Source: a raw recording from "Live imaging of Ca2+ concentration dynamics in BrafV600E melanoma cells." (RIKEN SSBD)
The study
The authors ask what triggers Ca2+ transients in mouse tumour cells, used as a proxy for prostaglandin E2 secretion. They image tumours in living mice and cultured melanoma cells, parental or lacking the thromboxane A2 receptor (Tbxa2r knockout), recorded in sequence in six dishes as medium and then receptor agonists were added.

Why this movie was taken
It is a baseline recording of one knockout dish before any addition; there is no stimulus. Serum-starved BrafV600E mouse melanoma cells express GCaMP6s (brighter when cytosolic Ca2+ rises); wide-field, 40x. Left: GCaMP6s in grey, one fixed contrast for the dish, gamma 0.7. Right: dF/F of the same field, black (0) through red and yellow to white (1 or more). F is each pixel's 20th percentile over the movie, background included; field-wide brightness changes were subtracted. Movement and focus shifts also appear in dF/F; a rise lasting the whole movie does not. There are 19 frames, about 10 s apart (4 s exposure), 0 to 180 s; 0.568 µm per pixel, binned 5 x 5, hot pixels rejected, lightly smoothed. Brief events between frames can be missed.

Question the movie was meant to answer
Does cytosolic Ca2+ change in unstimulated knockout cells, and if so, in which cells, when and for how long?

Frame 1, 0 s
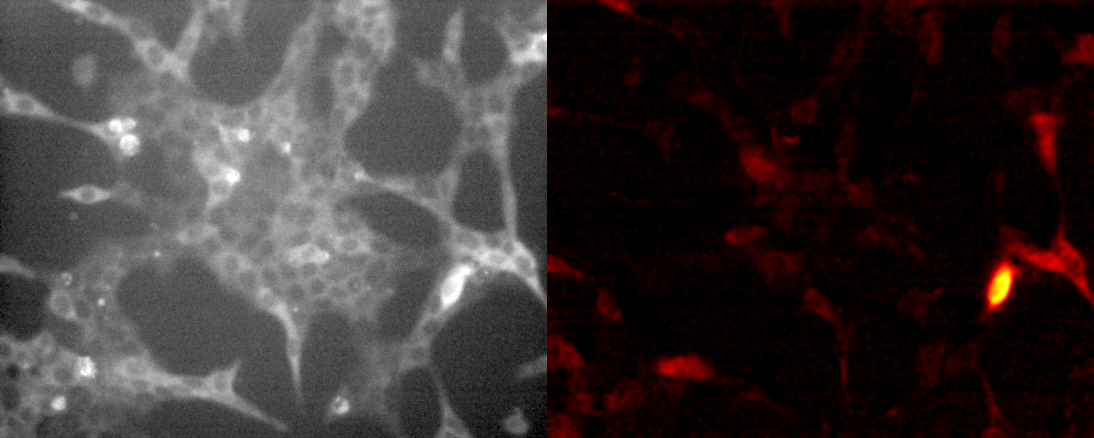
These are BrafV600E melanoma cells, packed into islands joined by strands of elongated cells. GCaMP6s fills their cytoplasm and is weaker over many nuclei, so these cells look like rings. In cells generally, cytosolic Ca2+ is kept near 100 nM by pumps. Gq-coupled receptors such as Tbxa2r raise it through phospholipase C and IP3, which opens ER stores, and entry across the plasma membrane can prolong the rise. Ca2+ also helps activate cPLA2, which frees arachidonic acid for prostaglandin synthesis, hence its use as a proxy for PGE2 secretion. With Tbxa2r gone and no agonist added, the recording asks what activity remains without thromboxane signalling through this receptor.

The dish is mostly quiet, but not silent. One spindle-shaped cell beside a strand is already in a strong Ca2+ elevation, with dF/F approaching the top of the scale throughout its body, so its rise began before recording. Adjoining strand cells, and a few in the islands, are modestly above their own later low levels; they may be finishing smaller transients, though slight movement or uneven bleaching could contribute. Several rounded bright cells show little dF/F, so their brightness is probably steady, from high reporter content, cell thickness or sustained Ca2+. One frame cannot show whether the neighbours' elevations are linked.

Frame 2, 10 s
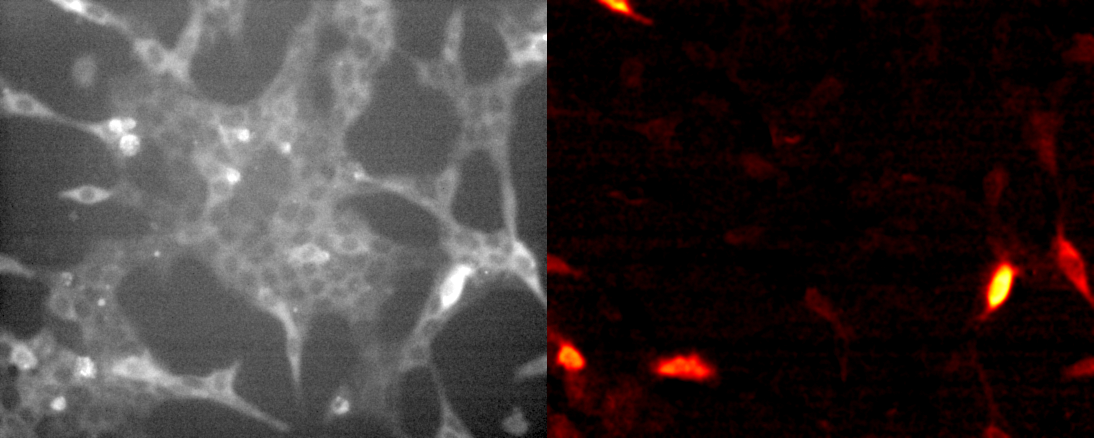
Individual knockout cells are raising cytosolic Ca2+ without added agonist, so Tbxa2r is not needed for this activity. Three well-separated cells climb steeply within one 10 s interval, to dF/F of about 0.4 to 0.6: an elongated cell at the base of the lower strand, a compact cell in the lower-left island, and a cell cut off by the top edge. All three were faintly raised at 0 s, so they had already begun. In the first two, dF/F rises across the cell body while most touching neighbours stay low, which argues against a wave spreading through the sheet. ER release through IP3 receptors, perhaps driven by other Gq-coupled receptors, or Ca2+ entry could produce this; the frames cannot separate them.

The spindle cell remains at a dF/F of about 0.7 to 0.8, so its elevation is sustained. The elongated strand cell at the right edge also climbs, more modestly, from about 0.2 to nearly 0.3. The junction cell between these two and the cell higher in the same strand lose more than half their signal, as do several island cells. Quiet cells dim far less over this interval, so bleaching cannot account for these falls and Ca2+ clearance is the likelier reading.

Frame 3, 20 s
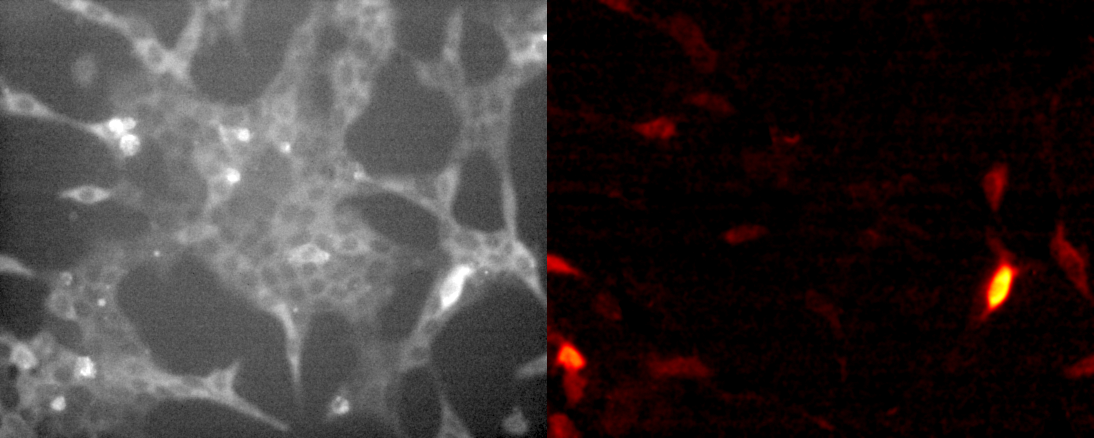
Individual knockout cells are clearing Ca2+ at very different rates. Two of the cells that rose by 10 s, the elongated cell at the base of the lower strand and the one cut off by the top edge, have lost about four fifths of their dF/F, so these are brief transients with most of the fall completed within about 10 s. The elongated strand cell at the right edge has lost about half. SERCA and plasma-membrane pumps or exchangers probably do this once release stops. The compact lower-left cell stays high and the spindle cell holds its plateau, so release or entry must still offset clearance there, or clearance is slow.

Weaker rises build in the teardrop-shaped cell above the spindle cell, which was just beginning to rise at 10 s, in a cell beside the rounded bright cluster on the left, in a cell at the left edge, and in a few scattered cells. The cell touching the compact cell also climbs from a faint level. That could reflect gap-junction or paracrine coupling, but one pair could coincide by chance, and most neighbours stay quiet.

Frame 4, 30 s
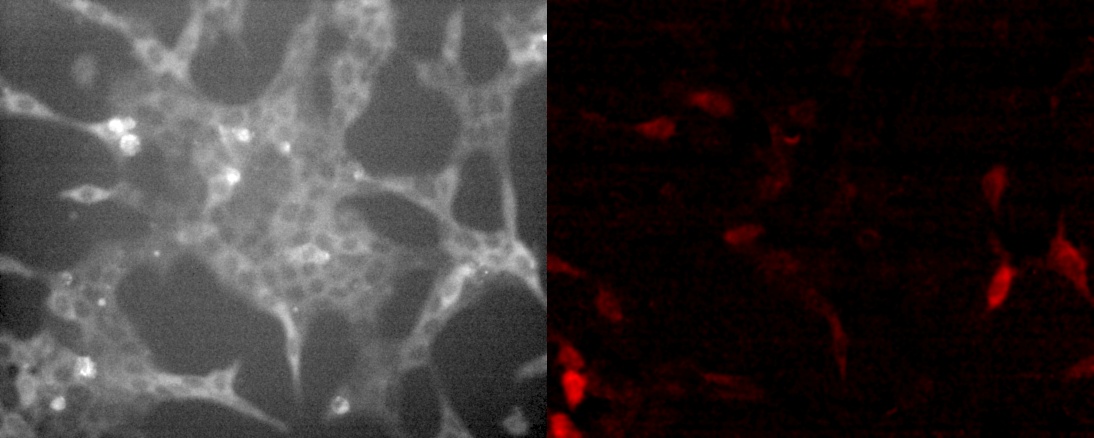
The spindle cell is now clearing its Ca2+. After holding its plateau for at least 20 s, its dF/F falls by about 70% in one interval, along its whole body. Release or entry has probably ended or weakened, letting pumps and exchangers dominate. GCaMP6s responds nonlinearly and can saturate, so Ca2+ may have begun falling earlier, behind the plateau.

In the lower-left island, the compact cell declines while its touching neighbour rises to overtake it, and a cell at the bottom corner also strengthens. This staggered order modestly strengthens the case for local coupling through gap junctions or a secreted signal, but independent transients remain possible.

The elongated cell at the right edge levels off at about half its 10 s signal instead of clearing fully, and the tapering cell below the central island rises weakly. The teardrop cell slips by about a third and stays raised, while the spindle cell loses most of its signal; both fall, but to very different degrees, so this frame says little about any link between them. Most of the sheet stays quiet, so activity remains confined to individual cells or small clusters.

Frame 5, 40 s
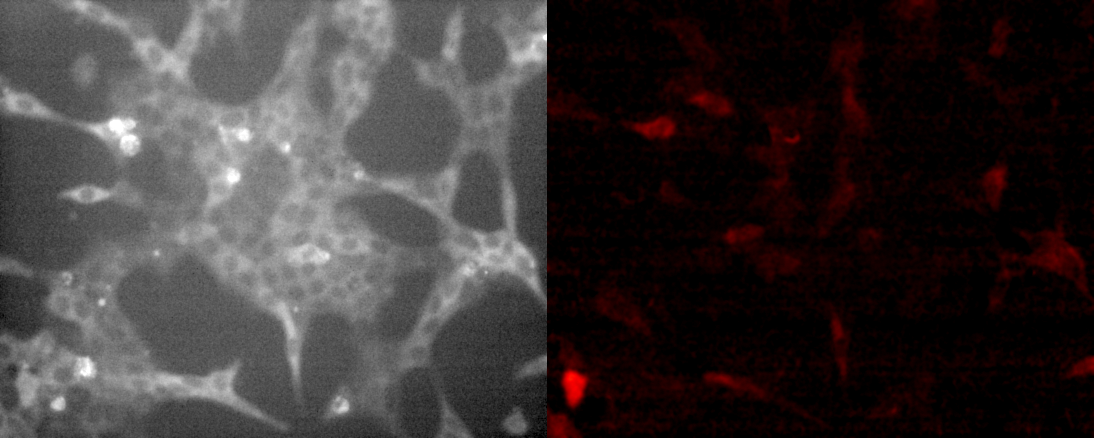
The spindle cell has now cleared most of its Ca2+, falling close to baseline within two frames of its plateau. Clearance in this cell is therefore not slow, which favours continuing release or entry as what held the plateau up.

At the right edge, the elongated cell resumes its decline, while weaker dF/F appears in the adjoining strand junction toward the spindle cell. This is compatible with a small Ca2+ or IP3 signal passing through gap junctions, but overlapping cells could also produce it, as could a brightness fluctuation, since many islands brighten faintly in the same frame.

In the lower-left island, the compact cell is nearly back to baseline and the corner cell fades, yet the neighbour that rose second stays high. The staggered timing persists, without proving coupling.

A thin process farther along the lower strand brightens modestly, to a dF/F of about 0.1. The elongated cell at the strand's base, which fired at 10 s, stays at baseline, so this signal belongs to a neighbour or to the shared brightening and is not a second transient in that cell. A faint rise also runs down the strand entering the central island from the top; it needs later frames, because the same fluctuation could mimic it. The teardrop cell holds its low plateau.

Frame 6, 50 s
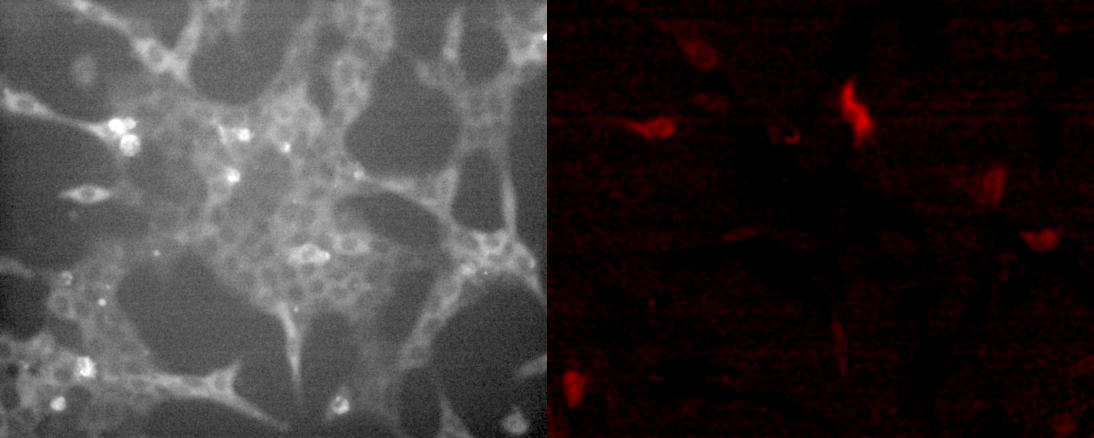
A cell where the top strand enters the central island is now in a clear Ca2+ rise, though at a dF/F of 0.2 to 0.3 it is much smaller than the spindle cell's. At 40 s it was only faintly raised. Now dF/F fills its elongated body while the cells it touches stay near baseline, so release or entry has been triggered within this one cell and has not visibly spread. The wider faint rise along that strand has vanished, as have several diffuse island patches. The islands dim together by about 5% relative to the medium without becoming less sharp, which suggests that much of that earlier signal was a shared brightness fluctuation rather than a strand-wide transient.

At the right strand junction, the branching signal fades and one compact cell on the junction's upper side rises instead, which weakens my earlier suggestion of gap-junction spread there. In the lower-left island, the second cell is now clearing, roughly 40 s after it began climbing. A cell in the upper-left strand rises weakly, while the cell beside the rounded bright cluster and the teardrop cell remain raised. Without agonist, activity keeps passing to new, scattered cells, each on its own time course.

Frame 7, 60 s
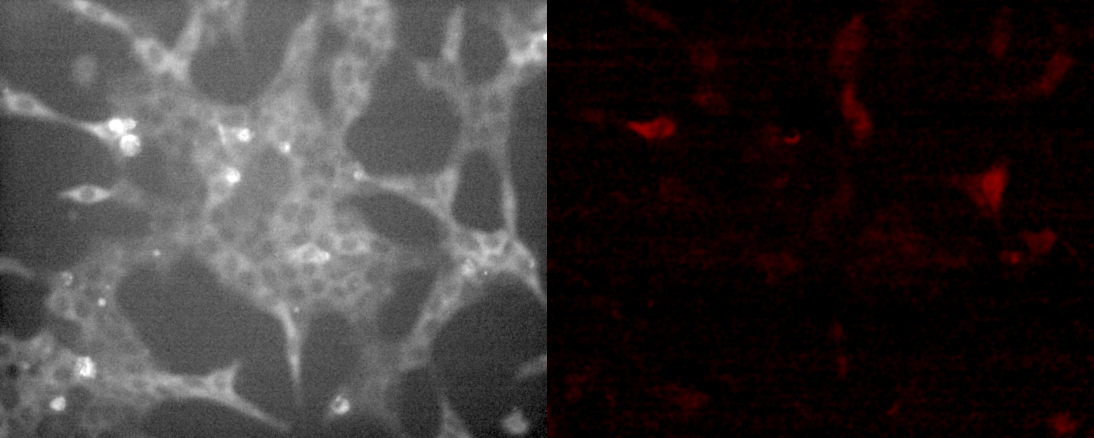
Individual knockout cells are again moving in opposite directions. The cell where the top strand enters the central island is already clearing Ca2+: its dF/F falls by more than half along the whole body, one frame after its peak. Release or entry there was probably brief, unlike the spindle cell's held plateau. The lower-left island's second cell has also returned close to baseline, and the compact cell at the right junction is declining.

The teardrop cell instead climbs above its low plateau, with dF/F filling its body and extending into its tapering processes. Renewed ER release or increased entry would explain this second step. An elongated cell in the upper-right strand rises weakly.

Faint dF/F also returns farther up the top strand, next to the clearing cell. That could be coupling, but a similar signal appeared at 40 s and vanished at 50 s, and diffuse island patches have returned with it. The cells do not change in sharpness, so a shared brightness fluctuation is more likely than either coupling or a focus shift.

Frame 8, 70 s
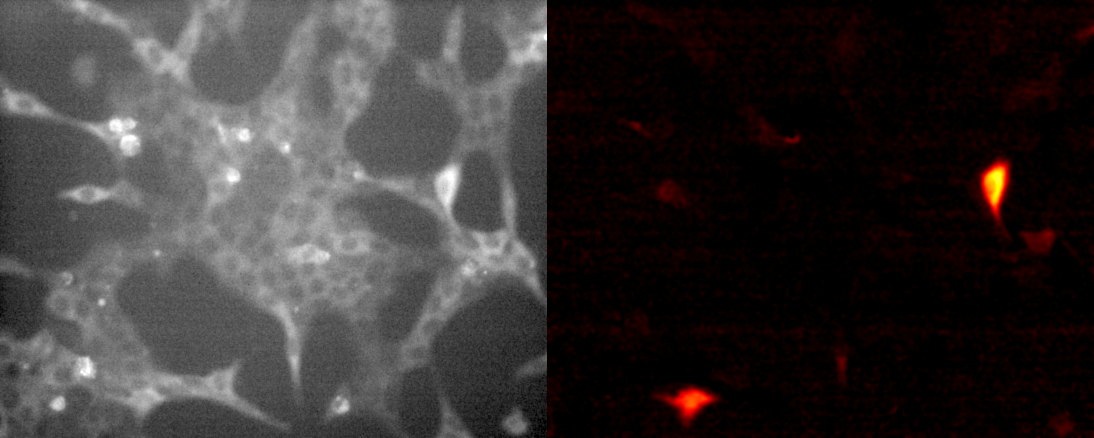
The teardrop cell has gone from a low plateau to a large Ca2+ rise, the strongest since the spindle cell's. After its step up at 60 s, dF/F now reaches about 0.7 throughout its body and weakens along the process toward the right junction. The plateau had not been climbing between 30 and 50 s, so this was a held low level, one step and then a surge. Such a sequence would fit regenerative release, with Ca2+ sensitising IP3 receptors until many open together, although entry could contribute. Touching cells do not follow, and the compact junction cell stays only modestly raised. The broader flank I assigned to the teardrop cell at 60 s has darkened during the surge, so it was probably an adjoining cell or part of the shared brightening.

A star-shaped cell where the lower strand leaves the lower-left island also rises strongly from a faint level, about 210 µm away, too far to suggest direct coupling.

The top-strand cell is back to baseline, completing its transient within about 20 s of its peak frame. The faint signal farther up the strand weakens by about half as the diffuse island patches fade, which fits a shared brightness fluctuation, though a weak rise may remain there. The cell beside the rounded bright cluster has mostly cleared too.

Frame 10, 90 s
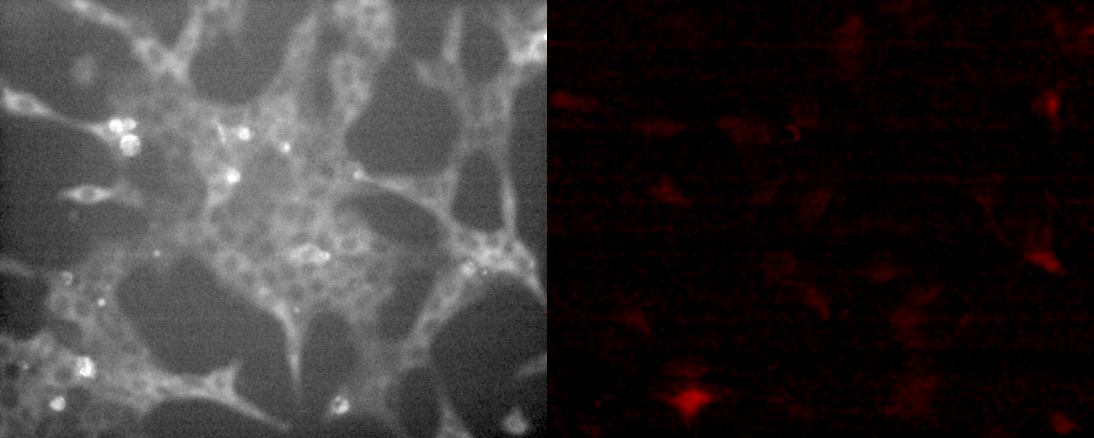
The teardrop cell has ended its surge and cleared its Ca2+ within 20 s: dF/F roughly halves by 80 s and is almost gone by 90 s, below the low plateau it held beforehand. Both the burst and the weaker preceding release or entry have therefore subsided. Store depletion or Ca2+-dependent inhibition of IP3 receptors could explain this, with pumps then dominating.

The star-shaped cell follows about one frame later. It strengthens by about a quarter at 80 s, then loses some two thirds of its signal by 90 s, while its neighbours show no comparable rise. Both large transients stayed essentially within single cells.

At the right strand junction, the compact upper cell fades at 80 s, then dF/F appears at 90 s in a different cell just below it, with no overlap between the two. This is activity moving to a neighbour, not a second rise in the first cell; its link to that cell or to the teardrop cell remains unproven. A small cell in the upper-right strand also rises weakly. Diffuse patches return faintly across the islands, more like a brightness fluctuation than shared Ca2+ signalling.

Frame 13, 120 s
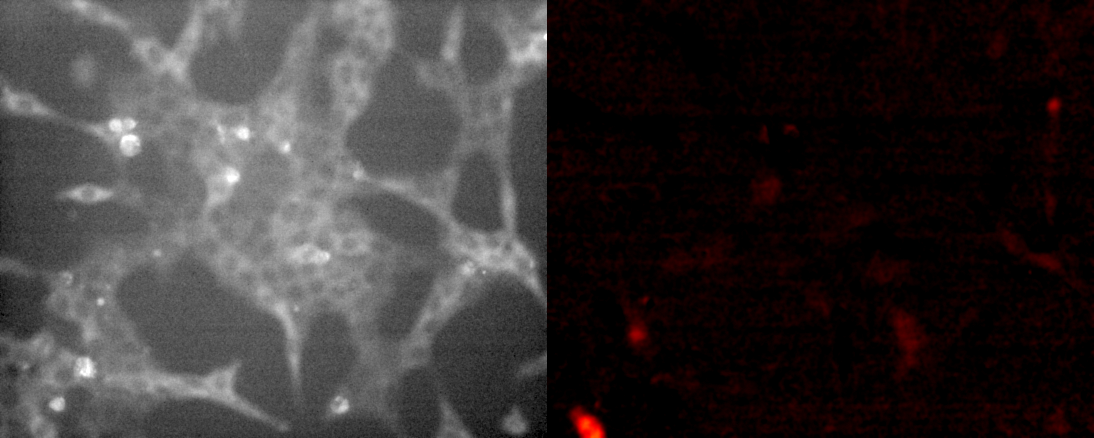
A cell in the bottom corner of the lower-left island has started a strong, sustained Ca2+ elevation. Its dF/F is near baseline at 90 s, nearly 0.3 by 100 s and still creeping up, to about 0.4, at 120 s. A rise lasting at least 20 s implies continuing release or entry against the pumps, as in the spindle cell. The cell that rose weakly in this corner at 30 s is a neighbour about 15 µm away, which stays quiet now, so this is a first transient for the corner cell.

The star-shaped cell clears by 100 s. As it fades, the adjoining elongated cell at the base of the lower strand rises briefly to about 0.1 and is quiet again by 110 s. This is the cell that fired at 10 s, so it has probably raised Ca2+ twice; coupling to the star-shaped cell is possible, but the rise is small. By 120 s another lower-left island cell rises, a little apart from the corner cell, with no visible wave linking them.

The lower cell at the right junction, which began at 90 s, peaks around 100 s and has halved by 120 s, while the upper junction cell stays quiet. A dim cell below the central island strengthens slightly from 100 to 120 s although the diffuse patches vanish at 110 s, making a real, modest rise more plausible there.

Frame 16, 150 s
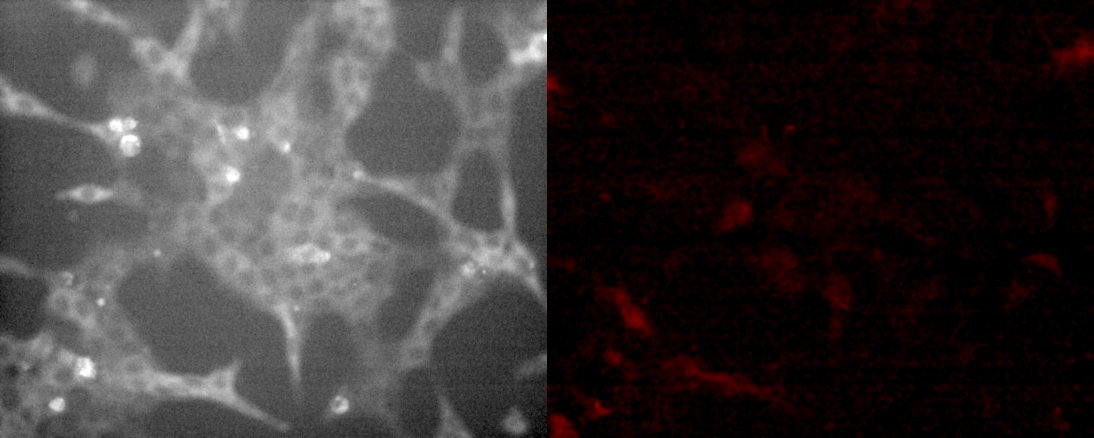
Strong Ca2+ activity has subsided, leaving weaker elevations in a few cells. The corner cell of the lower-left island loses about half its Ca2+ signal by 130 s and is back to baseline by 140 s. What remains in that corner belongs to its neighbour, the cell that rose at 30 s, which climbs to a dF/F of about 0.15 at 140 s and is still raised at 150 s. That neighbour has therefore fired twice, and release or entry in the corner cell has stopped.

Along the island's inner edge, the compact signal of 120 s fades over the next 20 to 30 s. A longer adjoining cell, about 10 µm away, rises meanwhile to about 0.1 and holds through 150 s. Coupling between them is possible, but the signals are small and overlap at 130 s. A cell at the left edge peaks at 140 s and halves by 150 s, and a cell at the upper-right edge begins to rise at 150 s.

At the right junction, the lower cell peaks again at 130 s, higher than at 100 s, and fades by 150 s, so it is probably firing repeatedly. The dim cell below the central island returns to baseline by 140 s.

The lower strand brightens, darkens and brightens again along with the diffuse island patches, without a change in sharpness, which favours a shared brightness fluctuation over a spreading wave. A compact cell on the central island's left side may be starting a rise at 150 s.

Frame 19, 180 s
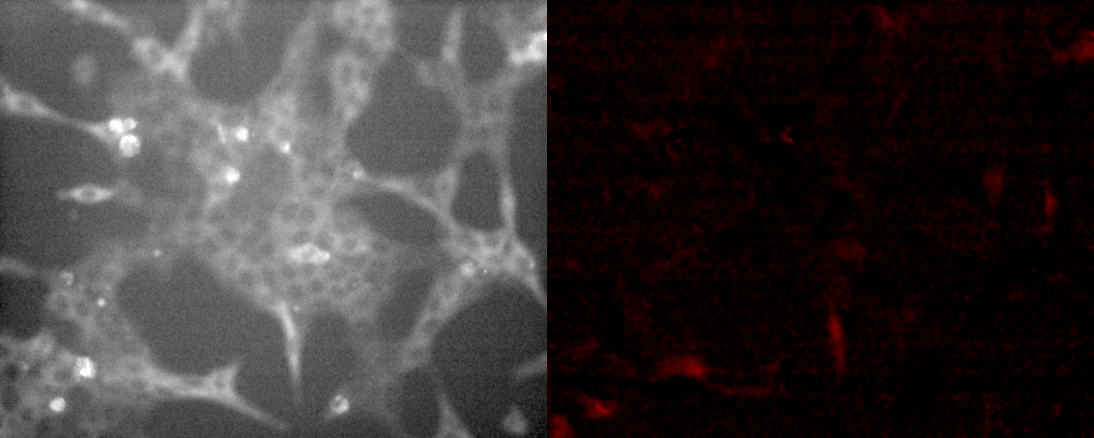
The knockout cells end the baseline in a low-activity phase, with a few modest Ca2+ rises and no new surge. The cell at the upper-right edge gives the clearest one: it peaks at a dF/F of about 0.2 at 160 to 170 s and loses more than half by 180 s. The tapering cell below the central island climbs gradually from 160 to 180 s, its signal extending along the process; slow release or entry could explain this, though slight movement of so thin a cell could contribute. Where the lower strand leaves the lower-left island, the broad signal contracts to one compact patch that persists to 180 s. The patch lies in the cell that fired at 10 s and rose weakly at 100 s, so a modest renewed rise is more likely there than the brightness fluctuation I favoured at 150 s.

Other cells are clearing. The inner-edge cell of that island fades steadily, and a nearby small cell peaks at 160 s and falls. The compact cell I suspected of starting a rise was already fading by 160 s. The teardrop cell brightens very faintly again at 180 s.

Across the recording, cells lacking Tbxa2r produced asynchronous, mostly single-cell transients lasting from about 10 s to tens of seconds. Without parental cells here, whether Tbxa2r loss changes their frequency remains open.

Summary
Pumps keep cytosolic Ca2+ low in these cells until ER release or entry raises it, and GCaMP6s reports the balance. Cells lacking Tbxa2r, with no agonist added, produced scattered, asynchronous rises within a mostly quiet sheet. The spindle cell held a dF/F of about 0.7 to 0.8 from 0 to 20 s, had lost about 70% of it by 30 s and was nearly at baseline at 40 s. A top-edge cell and the cell at the base of the lower strand peaked at 10 s and had mostly cleared by 20 s. In the lower-left island, one cell rose by 10 s and its touching neighbour overtook it by 30 s. The top-strand cell fired briefly and modestly at 50 s. The teardrop cell held a low plateau, stepped up at 60 s, surged at 70 s and cleared by 90 s. The star-shaped cell also rose at 70 s and faded by 100 s. The lower-left corner cell stayed high from 100 to 120 s and was back to baseline by 140 s. After that only weaker rises remained. No wave crossed the sheet. IP3-driven release is plausible throughout, but was not tested.

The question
The movie answers partly. Cytosolic Ca2+ clearly changes in some unstimulated knockout cells: the spindle cell (0 to 40 s), top-edge and lower-strand cells (0 to 20 s), lower-left island cells (10 to 60 s), top-strand cell (50 to 70 s), teardrop cell (20 to 90 s, surge at 70 s), star-shaped cell (70 to 100 s), corner cell (100 to 130 s) and upper-right edge cell (150 to 180 s). Strong phases lasted from about 10 s to at least 20 s, and some weaker rises lasted longer. The spindle cell's onset precedes the recording, and 10 s sampling blurs durations and can miss brief events. Diffuse island signals, as at 40, 60, 130 and 150 s, rise and fall together without a change in sharpness and are probably brightness fluctuations. This dish had more active sites than two parental dishes given medium, but another knockout recording given medium was about as quiet as those, so the difference cannot be assigned to genotype. Ca2+ concentrations and PGE2 release cannot be judged here; in MDCK cells only about a tenth of Ca2+ transients evoked the PGE2-mediated response in neighbours (PMC10945702).

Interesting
1. The teardrop cell held a low, flat plateau before its surge, whereas the top-strand cell fired briefly. A maintained low level could leave IP3 receptors close to a regenerative threshold. The pattern is clear, but the mechanism is a guess. Faster imaging with a Gq inhibitor, or in Ca2+-free medium, would help separate release from entry.

2. Touching cells in the lower-left island rose in sequence between 10 and 30 s. Gap junctions or a secreted signal such as ATP could link them. Confidence is low, since it is one pair and most neighbours stayed quiet. Gap-junction block, apyrase, and comparing neighbour timing with shuffled cell positions would test it.

3. Some cells seem to fire repeatedly. The lower cell at the right junction peaked near 100 and 130 s, a cell at the lower-left corner near 30 and 140 s, and the cell at the base of the lower strand at 10 s, then weakly at 100 s and by 180 s. These may be intrinsically excitable cells. Confidence is moderate, since the outlines match each time, and lower for the small last rise. Longer recordings with a nuclear marker and a Ca2+-insensitive reference fluorophore would test this.

